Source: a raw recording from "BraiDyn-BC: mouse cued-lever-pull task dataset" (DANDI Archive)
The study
25 water-restricted, head-fixed mice were trained over 15 sessions to pull a lever with the right forelimb within 1 s of a tone and hold it for water, while the dorsal cortex was imaged. The dataset was made to relate cortex-wide activity to movement and to behavioural change during learning.

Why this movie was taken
It is one routine excerpt of many, not chosen for its content. Awake female VGluT1-Cre::Ai162 mouse, 217 days old, training day 14. Wide-field imaging through intact skull; GCaMP6s in excitatory neurons reports population calcium, not single cells. Olfactory bulbs at top, visual cortex at bottom, left hemisphere on the left. Left panel: blue-excited fluorescence, fixed contrast. Right panel: blue minus violet dF/F (brighter = more active), relative to each pixel's 25th percentile in this clip, -5.8% (black) to +29.4% (white); some blood-flow signal remains on vessels. 0 to 59.4 s, 199 frames about 0.3 s apart, each averaging 9 raw frames, so fast events are blurred. Tone and successful pull at 3.8 s, water at 4.2 s; sensors also logged repeated lever-pulling bouts and licking throughout. Spatial scale not recorded.

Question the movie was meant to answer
Where and when does dorsal cortical activity change, if at all, around the tone, lever pulls, licking and body movement?

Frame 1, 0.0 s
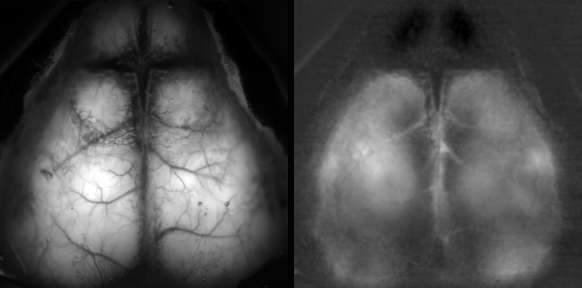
The dorsal cortex of this awake mouse works as a set of linked territories: frontal motor areas behind the olfactory bulbs, limb, mouth and whisker somatosensory cortex further back and to the side, retrosplenial cortex along the midline, and visual cortex at the rear. Glutamatergic neurons here carry GCaMP6s, whose fluorescence rises as spikes and inputs bring calcium into cell bodies, dendrites and axons, so each pixel sums a population. Descending motor output crosses the midline, so a right-forelimb pull should draw most directly on left motor cortex, while licking normally engages both sides. The coming tone, pull and water test how these territories are recruited on day 14, in a trained animal.

The cortex is already active almost 4 s before the tone, and the animal is already acting: the lever and lick sensors log a brief pull and lick from 0.1 s. Left central sensorimotor cortex, probably including limb areas, stands above its own low baseline more strongly than its right counterpart, and a right lateral focus, anterolateral frontal cortex on both sides and right posterior, probably visual, cortex are also raised. Medial frontal and retrosplenial cortex are quieter, and the bulbs lie below baseline. The logged pull suits the left bias, although one frame cannot separate it from licking or posture. Signal along the sinus and veins is probably residual blood flow, not neuronal activity.

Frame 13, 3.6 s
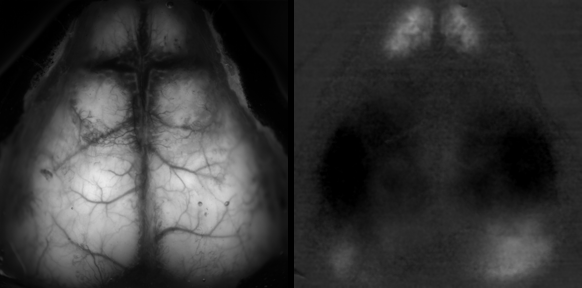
Sensorimotor cortex has dropped from a broad active state into a trough just before the tone. Activity first spread, with both lateral somatosensory edges and both visual cortices joining left central cortex by 0.6 s, then faded within about a second. That pace fits population firing falling away while GCaMP6s releases its calcium. The lateral edges, probably whisker or mouth cortex, outlasted the centre. After a faint frontal and right lateral return at 2.4 to 2.7 s, lateral somatosensory cortex lies well below baseline on both sides by 3.6 s. The sensors log no pull or lick between 0.4 and 4.0 s, so loss of motor drive and touch feedback is the likely cause. The uncorrected fluorescence sinks with it, so the blood-flow correction does not create the trough.

The quieting is not global. Posterior, probably visual, cortex dipped at 2.1 to 2.4 s and has recovered, more strongly on the right. The olfactory bulbs became active from 0.9 s, weakened by 2.1 s and returned, their patchy signal probably reflecting changing sniffing or odour input to mitral and tufted cells. The sinus signal faded by 0.6 s.

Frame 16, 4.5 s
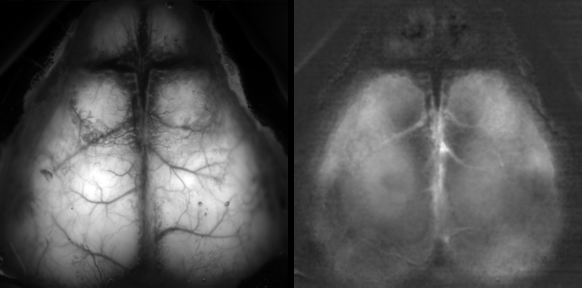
The trained animal's tone-pull-water sequence coincides with a rapid, bilateral recruitment of dorsal cortex out of its trough. The tone sounds at 3.8 s, lick contacts start at 4.0 s, and lever pulling and water are logged at 4.2 s. Frontal cortex lifts first, at 3.9 s, while lateral somatosensory cortex is still low; by 4.2 s central sensorimotor cortex has joined, and by 4.5 s anterolateral frontal cortex and the lateral margins, probably mouth-related, are strongest on both sides. That symmetry fits preparing and making licks. The frontal lift comes before the logged pull, as preparation or a response to the tone would, but all these events fall within two frames, so they cannot be separated here. Left and right central cortex rise almost equally, to about 13 and 12%, the left around a dimmer core, so a right-forelimb pull does not give an obvious left bias.

Recruitment is uneven: medial frontal and parasagittal cortex lag. The posterior foci become less distinct, and bulb activity collapses, perhaps because sniffing changes.

The sinus and its tributaries brighten within one frame, already at 3.9 s, faster than typical activity-driven blood flow, so body movement probably shifted venous blood or the brain itself.

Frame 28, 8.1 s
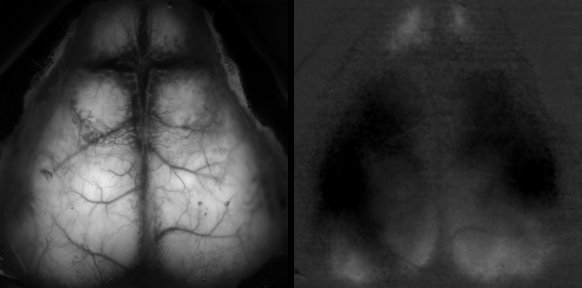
The reward-period activity moves backward through the cortex and then collapses as the pull ends. Frontal cortex weakens from 5.1 s while both central foci, probably limb and trunk somatosensory cortex, strengthen and peak at 6.3 to 6.9 s, filling the left focus's dim core. The lever log shows pulling from 4.2 to 6.8 s, yet the right focus is the stronger, about 23% against 17% on the left. A right-forelimb pull is therefore accompanied by strong ipsilateral recruitment, probably from bracing with the other limb or posture, with its touch feedback. Visual cortex surges last, at 6.6 to 6.9 s, most strongly on the left, perhaps through arousal or movement-related input.

Within 0.6 s of the end of pulling most of this activity falls sharply, and by 8.1 s frontal and lateral somatosensory cortex lie well below baseline. Lick contacts are logged across 4.0 to 9.5 s, so this trough follows the end of pulling rather than the end of the drinking period, and frontal activity does not simply follow licking. Visual cortex again stays above the trough. The bulbs reactivate by 5.7 s and outlast the sensorimotor peak, probably with renewed sniffing. The sinus signal is gone by 6.9 s.

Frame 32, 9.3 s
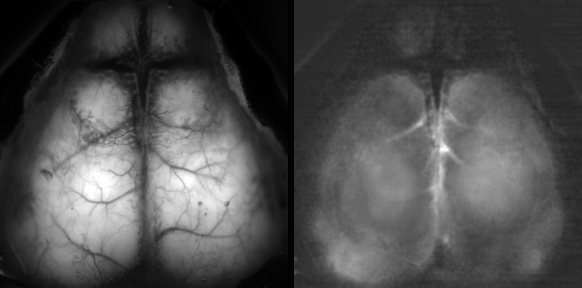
The sensorimotor network leaves its trough again, this time around an uncued pull: no tone or water is logged nearby, but lever pulling runs from 9.1 to 10.2 s. The order differs from the reward response. Lateral somatosensory cortex loses its deficit by 8.4 s. Both central foci, probably limb and trunk cortex, and a right lateral patch rise faintly at 8.7 s, before the logged pull, and the central pair leads at 9.0 s. Frontal cortex strengthens clearly only by 9.3 s, when nearly the whole dorsal cortex is raised. Central foci of similar strength, the right slightly stronger, during a right-forelimb pull again suggest that the other limb or posture is engaged too.

Visual cortex swings the other way first: its trough-period activity fades and parts dip below baseline by 8.7 to 9.0 s, before it rebounds, most strongly on the left. The bulbs also fall quiet by 8.7 s, then partly recover on the left.

The sinus and its veins brighten from 9.0 s, after the first cortical rise, again suggesting body movement; the same disturbance may add to the cortex-wide lift at 9.3 s.

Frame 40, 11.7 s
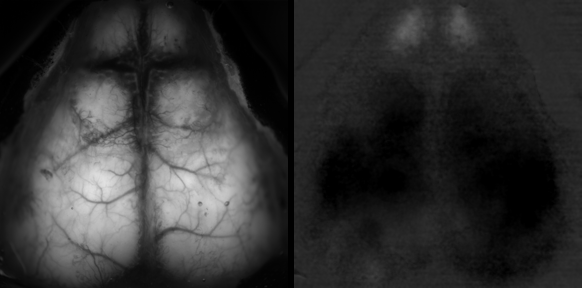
The uncued pulling bout peaks and then ends as the reward response did, with activity retreating backward before sensorimotor cortex falls into a third trough. At 9.6 s, while the right forelimb is logged as pulling, the right central focus is the strongest, about 17% against 13% on the left; left-limb or postural drive therefore accompanies the pull, and the side of the stronger focus is a poor guide to which limb moves the lever. Frontal cortex then fades by 10.2 to 10.5 s while both central foci persist, now nearly equal and partly split into lobes, probably forelimb and hindlimb territories. Visual cortex also outlasts frontal cortex, especially on the left.

By 10.8 s, about half a second after pulling ends, most of this activity has gone, and by 11.7 s lateral somatosensory cortex, the central foci and left frontal motor cortex lie far below baseline. The still-deepening trough fits lost movement drive plus calcium clearance. Left visual cortex now settles near baseline and the right falls slightly below it, unlike in earlier troughs.

The bulbs reactivate strongly by 10.2 s, then weaken after 10.5 s. Their rise late in a bout, as at 5.7 s, suggests sniffing resumes as movement wanes. The sinus signal disappears by 10.2 s, before the cortex quiets.

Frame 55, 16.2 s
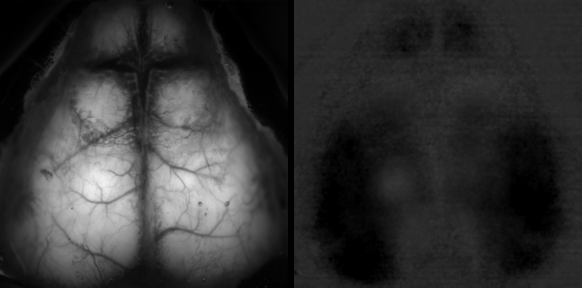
Cortex passes through another pulling bout, preceded by a different network state: frontal motor and retrosplenial cortex are active together while both central foci, probably limb cortex, stay low. This pattern appears at 12.6 s, just before pulling is logged from 12.8 s, and returns more strongly at 15.6 s, with lateral patches, probably whisker cortex, clearest the second time. No pull or lick is logged at 15.6 s and the load sensor is near its lowest, so vigorous limb or body movement is unlikely. Frontal, retrosplenial and whisker areas are known to be interconnected, so whisking or an internally driven state shift is plausible. Trough is therefore not one uniform state.

Between these episodes, anterolateral frontal cortex leads from 12.9 to 13.2 s, as the sinus briefly brightens, with the pull and a short lick bout. By 13.8 s the central foci dominate, the left somewhat more strongly, as right-forelimb use within a bilateral movement would produce. Activity has collapsed by 14.7 s, while visual cortex and the bulbs outlast it, as after earlier bouts.

The second medial episode fades within 0.6 s. At 16.2 s lateral somatosensory and left posterior cortex are deeply low and the bulbs are quiet; only the left central focus, back near baseline, stands out from its surroundings.

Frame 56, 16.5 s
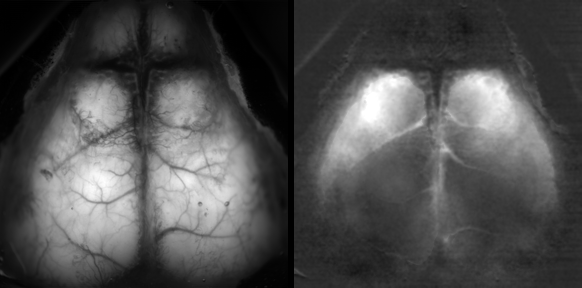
Anterolateral frontal cortex ignites on both sides within a single 0.3 s frame, as lever pulling and licking are both logged to start at 16.5 s. Its strongest point is on the left, at the top of the display range, and activity runs back along the lateral margins, probably mouth and face cortex, which were deeply low just before. Anterolateral frontal cortex holds a mouth motor field but partly overlaps the rostral forelimb area (PMC10255067), so licking and the forelimb pull could both drive it. The central foci, probably limb cortex, have risen only modestly, to about 4 to 6%, although the forelimb is already moving. This front-first order resembles the reward response and the 13.2 s bout, unlike the centre-led bout at 9 s.

Visual cortex only returns to near baseline, and the bulbs stay quiet. The sinus and tributary veins brighten in the same frame, suggesting body movement, but the uncorrected fluorescence rises by about 30% in frontal cortex too, so the blood-flow correction does not create the surge. On the left, activity stops sharply along a vein, sharper than scattered calcium light should look, so blood or overlying bone may be shaping that border.

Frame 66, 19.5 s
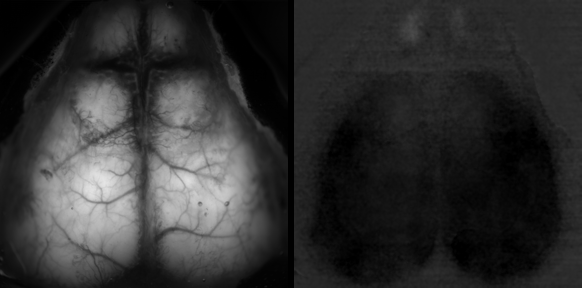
The front-led bout spreads backward while the animal holds its longest pull since the reward, then gives way to the most widespread trough so far. Anterolateral frontal cortex weakens by 17.1 s as both central foci, probably limb cortex, join. The left focus strengthens through 17.4 s and still exceeds the right at 18.0 s, when pulling, logged from 16.5 to 18.2 s, is about to end. Pulling and licking began together, so the later central peak reflects slower recruitment of limb cortex or its touch feedback, not a later switch from licking to pulling. Because left central cortex now lights up behind the vein, bone was not simply hiding signal there; the earlier border was probably partly functional.

Visual cortex rises late on both sides and the bulbs reactivate by 18.0 s, once the sinus signal has gone, repeating the late-bout order. Most sensorimotor activity has collapsed by 18.6 s; a right lateral patch, probably whisker cortex, lingers at 18.9 s.

By 19.5 s lateral somatosensory and visual cortex are both far below baseline, unlike earlier troughs that largely spared vision. The load sensor is near its lowest although lick contacts are logged across this span, so stillness of the body, perhaps with lower arousal, matters more than whether the animal licks.

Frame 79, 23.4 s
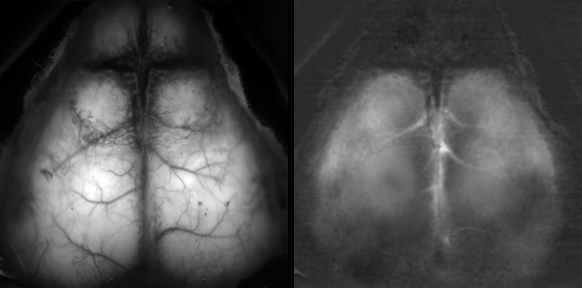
The network completes one full front-led cycle and starts another, and both match logged pulls, at 20.0 to 20.5 s and from 23.1 s, so uncued pulling now recurs every 3 to 4 s. By 20.1 s frontal cortex and the lateral, probably mouth-related, margins are active on both sides. At 20.7 s both central foci, probably limb cortex, stand out, the left being slightly larger, just after the pull ends. That rebound from the 19.5 s trough within about a second argues against a sustained fall in arousal or slow blood-volume change. Right visual cortex is already up at 20.1 s, so its rise is not always late, although it outlasts sensorimotor activity at 21.6 s. The bulbs surge at 21.3 s, as frontal activity ends.

After a pause at 22.2 s, frontal cortex restarts faintly on both sides at 22.8 s, just before the next pull, while left visual cortex and the left central core sit below baseline. By 23.4 s frontal, lateral and central cortex are strongly raised on both sides, but that left core still lags, as it did at 4.5 s; it may be a later-recruited limb territory. The sinus brightens at both onsets, consistent with body movement, while the bulbs stay quiet.

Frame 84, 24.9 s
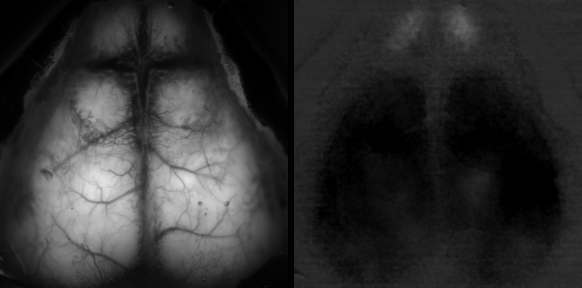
The bout peaks and collapses within about 1.2 s, with limb-related cortex again outlasting frontal drive. The left central core fills by 23.7 s, supporting a late-recruited territory, while visual cortex joins on both sides. Frontal cortex fades at 24.0 s, just as the logged pull of 23.1 to 23.9 s ends, while both central foci persist at similar strength. By 24.3 s the right focus is the stronger and contracts toward its posteromedial part, probably hindlimb or trunk cortex outlasting forelimb cortex; after the right forelimb has stopped pulling, a postural adjustment or left-limb movement would suit this.

A right lateral patch, probably whisker cortex, is already dim at 24.0 s and sinks below baseline by 24.3 s beside the active focus. Such local quieting suggests lost whisker input or local inhibition, though regional blood volume could contribute. Medial frontal cortex follows at 24.6 s, and by 24.9 s the trough covers most of both hemispheres, with the right central focus last to fade.

The bulbs rise strongly by 24.0 s, after the sinus signal has gone, and remain active, again consistent with sniffing as movement wanes.

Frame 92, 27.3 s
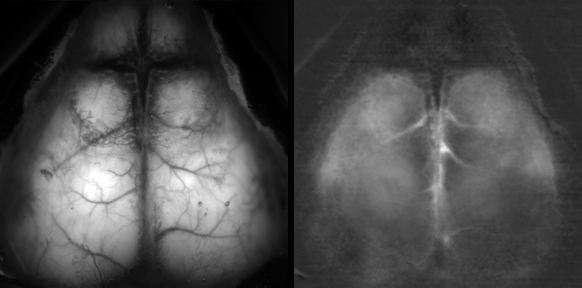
Cortex passes through the frontal-retrosplenial state again before the next pull, logged at 27.0 to 27.3 s. Anterolateral frontal cortex activates on both sides by 25.5 s, with no pull or lick logged and without the sinus brightening that marks most bout onsets, so preparation or a small face or whisker movement is more likely than vigorous body movement. Activity then shifts medially in frontal cortex and appears in lateral patches, probably whisker cortex, at 26.1 s, with retrosplenial cortex strongest at 26.4 s. Both central foci, probably limb cortex, stay below baseline, so limb drive seems absent or suppressed. Pulls also followed this state at 12.6 and 15.6 s; it may be a pre-movement stage, though not an obligatory one.

By 27.0 s the sinus and veins brighten as pulling and licking start, and this pattern dissolves into a broad rise, the left central core still lagging. At 27.3 s frontal cortex and lateral, probably mouth-related, margins lead on both sides, and that core has filled, the left focus exceeding the right. Posterolateral, probably visual, cortex recovers only towards baseline, and the bulbs fall quiet.

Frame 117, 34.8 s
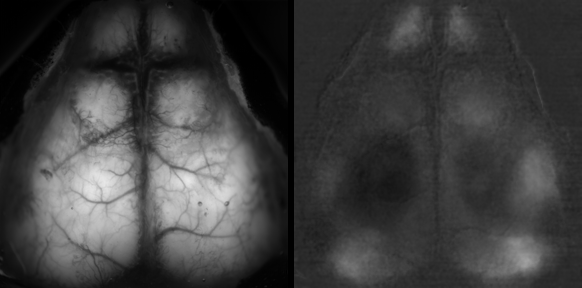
Limb-related cortex completes one bout and takes part in two more, around pulls logged at 30.2 to 31.3 and 32.9 to 33.8 s, before separating from whisker and visual cortex. In the first bout the left central focus peaks at 27.9 s, about 20% against 13% on the right and half a second after the pull ended; it still lingers at 28.5 s, and by 29.7 s a trough covers most of cortex, including visual cortex. Frontal cortex and the lateral margins lead the next rise at 30.0 to 30.6 s. Both central foci are strong by 31.2 s, but the left keeps rising to 31.8 s, about 23% against 13%, as right-forelimb use or its touch feedback within a bilateral movement could produce.

The next pause is only partial. At 32.4 s medial frontal cortex and two lateral patches, probably whisker or mouth cortex, are below baseline while the left central focus and visual cortex stay active. By 33.6 s sensorimotor activity has spread again. The bulbs rise from 31.2 s, when frontal activity has already halved, again consistent with sniffing as the pull wanes.

At 34.8 s both central foci are low, the left deeper, while a right lateral patch, probably whisker cortex, and both visual cortices stand out. Frontal cortex is weak and retrosplenial cortex near baseline, so this only partly resembles the 15.6 s state. No pull or lick is logged and the load sensor is near its lowest, so whisking or aroused pausing is plausible; such opposite local changes argue against one global blood-volume effect.

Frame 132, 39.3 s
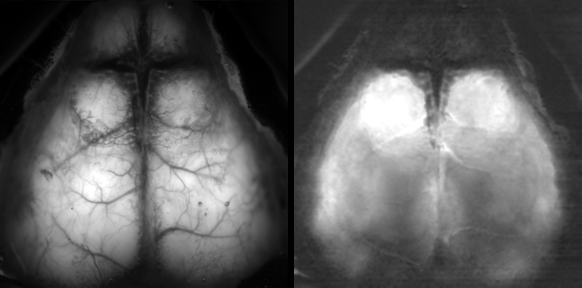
Sensorimotor cortex completes one more bout, then launches a frontal surge intense enough to exceed the display range on the left. The 34.8 s pattern now looks like entry into a trough: by 35.4 s the right lateral, probably whisker, patch is lost and both sensorimotor territories are deeply low, while visual cortex strengthens to about 16% on both sides. Vision then falls as frontal and lateral cortex restart at 36.0 to 36.3 s, just before a pull logged at 36.4 to 37.0 s, a swing consistent with the animal alternating between pausing and moving.

Both central foci, probably limb cortex, join by 37.2 s and outlast frontal cortex; the left one lingers at 38.4 s, more than a second after the pull ended, so later limb movement or touch feedback must sustain it. The bulbs reactivate by 37.8 s, late in the bout.

Frontal cortex, including its medial part, ignites at 39.0 s, before the sinus brightens and before pulling is logged from 39.3 s, so the surge probably prepares or commands the movement. By 39.3 s it peaks with the lateral margins and retrosplenial cortex while the central foci gain little. Vigorous licking or pulling with an arousal surge is plausible. The uncorrected fluorescence rises about as much, so the blood-flow correction does not create the surge. The bulbs are quiet again.

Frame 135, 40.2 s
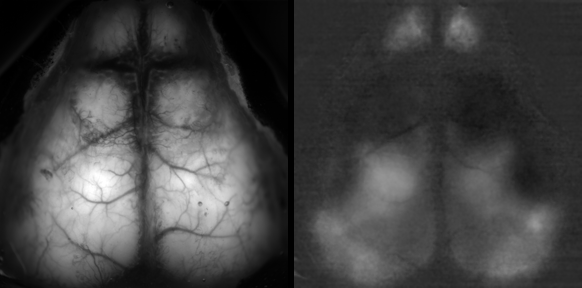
Activity leaves frontal cortex within 0.9 s and remains in limb-related and posterior cortex as the pull logged at 39.3 to 40.1 s ends. The frontal surge roughly halves by 39.6 s, nears baseline by 39.9 s and is at or slightly below it by 40.2 s, deeper on the right. Halving in about 0.3 s is faster than the roughly 0.6 s half-decay of an indicator reported to decay like GCaMP6s (PMC4846379). The uncorrected fluorescence falls as fast and the implied blood-flow term shifts by only a few percent, so blood or correction error can explain only part of it. The veins also lose their brightness by 39.9 s.

The left central focus, probably limb cortex, holds at about 12 to 14% throughout while the right holds at 8 to 11%; they stand out because frontal cortex falls away, not because they surge. Posterior cortex does rise, so this is real redistribution, not just a uniform decay, and the left bias suits right-forelimb use or its touch feedback. The adjacent lateral somatosensory strip sinks below baseline on the right.

Both visual cortices become distinct, along with a right posterolateral focus, perhaps auditory or higher visual cortex. The bulbs, below baseline at 39.6 s, activate sharply by 40.2 s, probably with renewed sniffing as the bout wanes.

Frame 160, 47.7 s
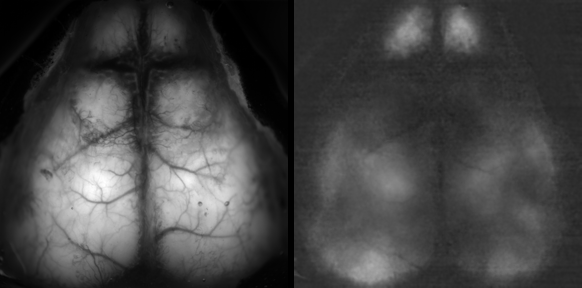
Cortex runs two more pulling cycles about 4 s apart, logged at 42.2 to 42.7 and 46.2 to 46.9 s, but limb cortex is recruited very differently in each. In the first, the left central focus is already strong amid the broad rise at 42.6 s and reaches the top of the display range at 43.2 s, half a second after the pull ends, against about 20% on the right. By 43.8 s both foci dominate, the left clearly larger, as right-forelimb use or its touch feedback within a bilateral movement would produce. In the second, frontal cortex and the lateral, probably mouth-related, margins match or slightly exceed the central foci at 46.5 s, and the left focus peaks at only about 16%, at 47.4 s. The second pull was no shorter, so limb-cortex amplitude does not simply follow logged pulling time; force, posture or feedback may differ. Sinus brightening accompanies both broad rises, so body or blood movement probably adds to them.

Before the second pull, at 45.9 s, midline frontal and retrosplenial cortex light up together while the central foci stay near baseline, repeating the state seen at 12.6, 15.6 and 26.4 s.

Visual cortex is among the deepest regions in the troughs at 41.7 and 45.0 s, then outlasts frontal cortex, most strongly on the left at 47.7 s. My earlier idea that vision is raised during pauses therefore does not generalise. The bulbs surge at 43.8 and 47.7 s, again as frontal cortex wanes, probably with renewed sniffing.

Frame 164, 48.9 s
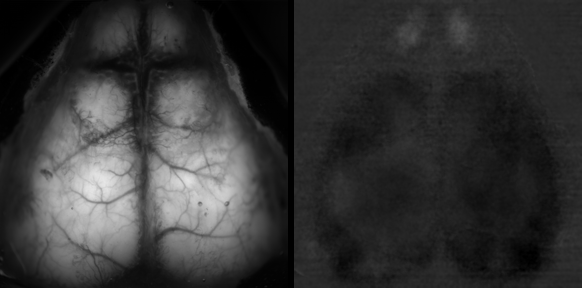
Sensorimotor cortex winds down into another widespread trough, but this time probable whisker cortex outlasts limb cortex. The modest left central focus weakens at 48.0 s and is nearly gone by 48.3 s, while lateral patches on both sides persist; only the right one still stands out at 48.6 s, and by 48.9 s it too has faded. Pulling ended at 46.9 s but lick contacts are logged across 46.2 to 53.0 s, so face movement or whisking continuing after limb drive ends would explain that order. Slower calcium clearance laterally is less likely, because earlier bouts ended with the central foci last.

Visual cortex loses activity unevenly: the right fades first, the left remains visible at 48.3 s, and posterolateral cortex then becomes one of the deepest regions. Midline cortex, including retrosplenial areas, falls less than the lateral margins, so a uniform blood-volume change cannot account for the whole pattern. The bulbs stay strong until 48.3 s, then dim with the trough, probably as sniffing or odour drive declines.

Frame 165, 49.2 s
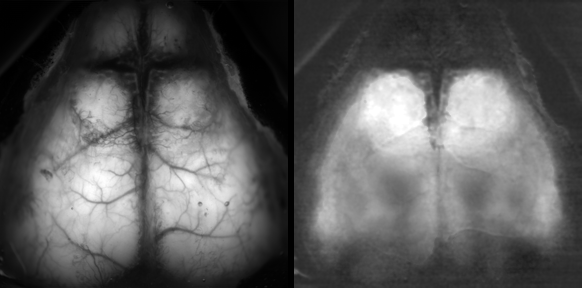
Frontal cortex drives the network out of its trough within a single 0.3 s frame, in the strongest ignition since 39.3 s, as pulling is logged from 49.4 s. Anterolateral and medial frontal cortex activate together on both sides, the left reaching the top of the display range, and the lateral margins, probably mouth and face cortex, join. Synchronous firing of many excitatory neurons can raise GCaMP6s this fast. Lick contacts were already being logged during the preceding trough, so licking alone would not explain the sudden start; the onset of a vigorous pull, with arousal, fits better, and the left excess could reflect the right forelimb.

Both central foci, probably limb cortex, have risen to about 11% but remain dim islands inside more active surroundings, and visual cortex is only slightly above baseline. This repeats the 39.3 s layout, suggesting a recurring front-first recruitment rather than a chance pattern. The bulbs switch off in the same frame, so sniffing or odour drive probably changes at bout onset.

The anterior sinus stays dark, so venous blood is unlikely to explain the frontal surge. The uncorrected fluorescence rises just as much and the image shifts by far less than a pixel, so neither the blood-flow correction nor brain displacement is likely to have inflated it much.

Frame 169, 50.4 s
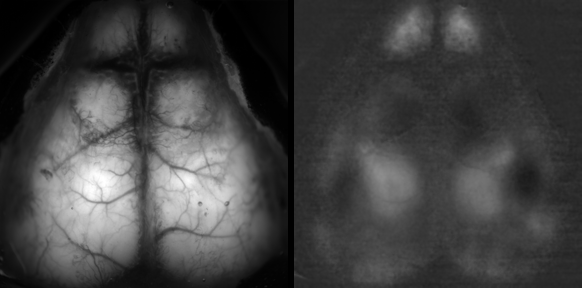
Limb-related cortex outlasts the front-first surge, repeating the 39.3 to 40.2 s sequence and strengthening the case for a recurring movement cycle. Medial frontal cortex fades first; left anterolateral frontal cortex, probably lick- or forelimb-related, is still distinct at 49.8 s. The left central focus, probably limb cortex, holds steady at about 12% from 49.5 to 50.4 s and the right at 9 to 11%. They change from dim islands into the most active territory because their surroundings fall, so this is sustained limb activity during the logged pull of 49.4 to 50.8 s rather than a wave arriving from the front. By 50.4 s medial frontal cortex is back near baseline, with small parts below it. The left focus is somewhat larger, but on the right a round posteromedial lobe and an anterolateral one, perhaps hindlimb and forelimb, are both active, so bilateral limb or postural engagement accompanies the pull.

Lateral somatosensory cortex, probably whisker, sinks beside these foci, deepest on the right, suggesting lost input or local inhibition. A small right posterolateral focus, perhaps auditory or higher visual cortex, stays active. The bulbs surge by 50.4 s, probably with renewed sniffing.

The sinus brightens at 49.5 s, after the frontal onset, and clears at 50.1 s. The central foci do not drop with it, so movement or blood can have exaggerated the frontal fall only locally.

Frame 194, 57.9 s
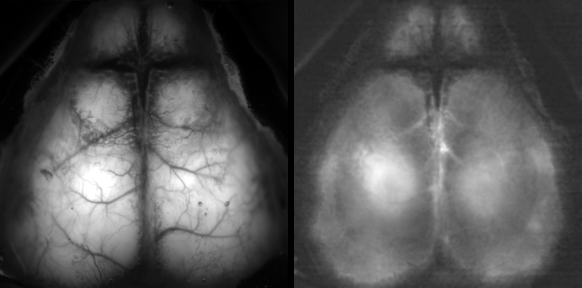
Sensorimotor cortex completes another front-to-limb cycle, then recruits left limb cortex unusually strongly. After the 51.6 s trough, frontal cortex restarts at 51.9 s, before pulling is logged at 52.4 to 53.9 s, and frontal cortex and the lateral, probably mouth-related, margins lead while the left central core lags as a dim island through 52.8 s. By 54.0 s both central foci dominate, the left more strongly, with visual cortex and the right posterolateral focus active. The core's repeated delay supports a limb territory recruited late in the movement.

After a trough at 55.5 s, pulling is logged from 56.2 to 57.7 s. The sinus brightens at 56.1 to 56.4 s with the onset, and by 56.7 s, when it has faded, frontal, lateral, visual and central cortex are all raised, the core included. The sinus brightens again at 57.6 to 57.9 s, perhaps with a second pull or the release. At 57.9 s the left central region exceeds the right, about 22% against 16%; the right forelimb or its touch feedback could produce this, and blood signal alone would not explain such a one-sided focus.

The bulbs are below baseline from the 55.5 s pause through the frontal rise. They activate at 57.3 to 57.6 s as frontal activity drops to about 4%, and are already weakening at 57.9 s as it recovers, so they keep following the frontal wane.

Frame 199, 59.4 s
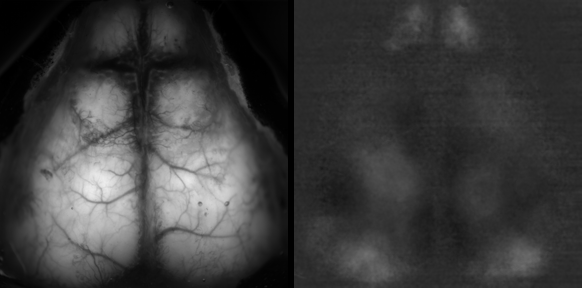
Left limb cortex again reaches the top of the display range, as it did at 43.2 s, then falls nearly silent within about a second. The left central focus peaks at 58.2 to 58.5 s, just as the sinus signal vanishes and the surrounding cortex stops rising, so blood signal cannot explain it. The log ends pulling at 57.7 s and licking at 57.9 s, so the peak comes about half a second after the pull. Touch feedback and release of the lever, with the slow calcium indicator, may therefore contribute as much as the motor command; the smaller, active right focus indicates bilateral or postural involvement too.

Frontal cortex fades by 58.5 s except for a small left medial patch, possibly premotor, which lasts until 58.8 s alongside the left focus. Both foci then decline together and are faint by 59.4 s, a pace consistent with GCaMP6s releasing calcium after firing stops. Probable whisker cortex dips below baseline beside them, on the right at 59.1 s and then on the left.

Visual cortex on both sides outlasts limb cortex. The bulbs dip at 58.2 s, just after the second frontal rise, resurge and then weaken, especially on the left, probably following sniffing. Right anterolateral frontal cortex rises faintly at the end, too weakly to call a new bout.

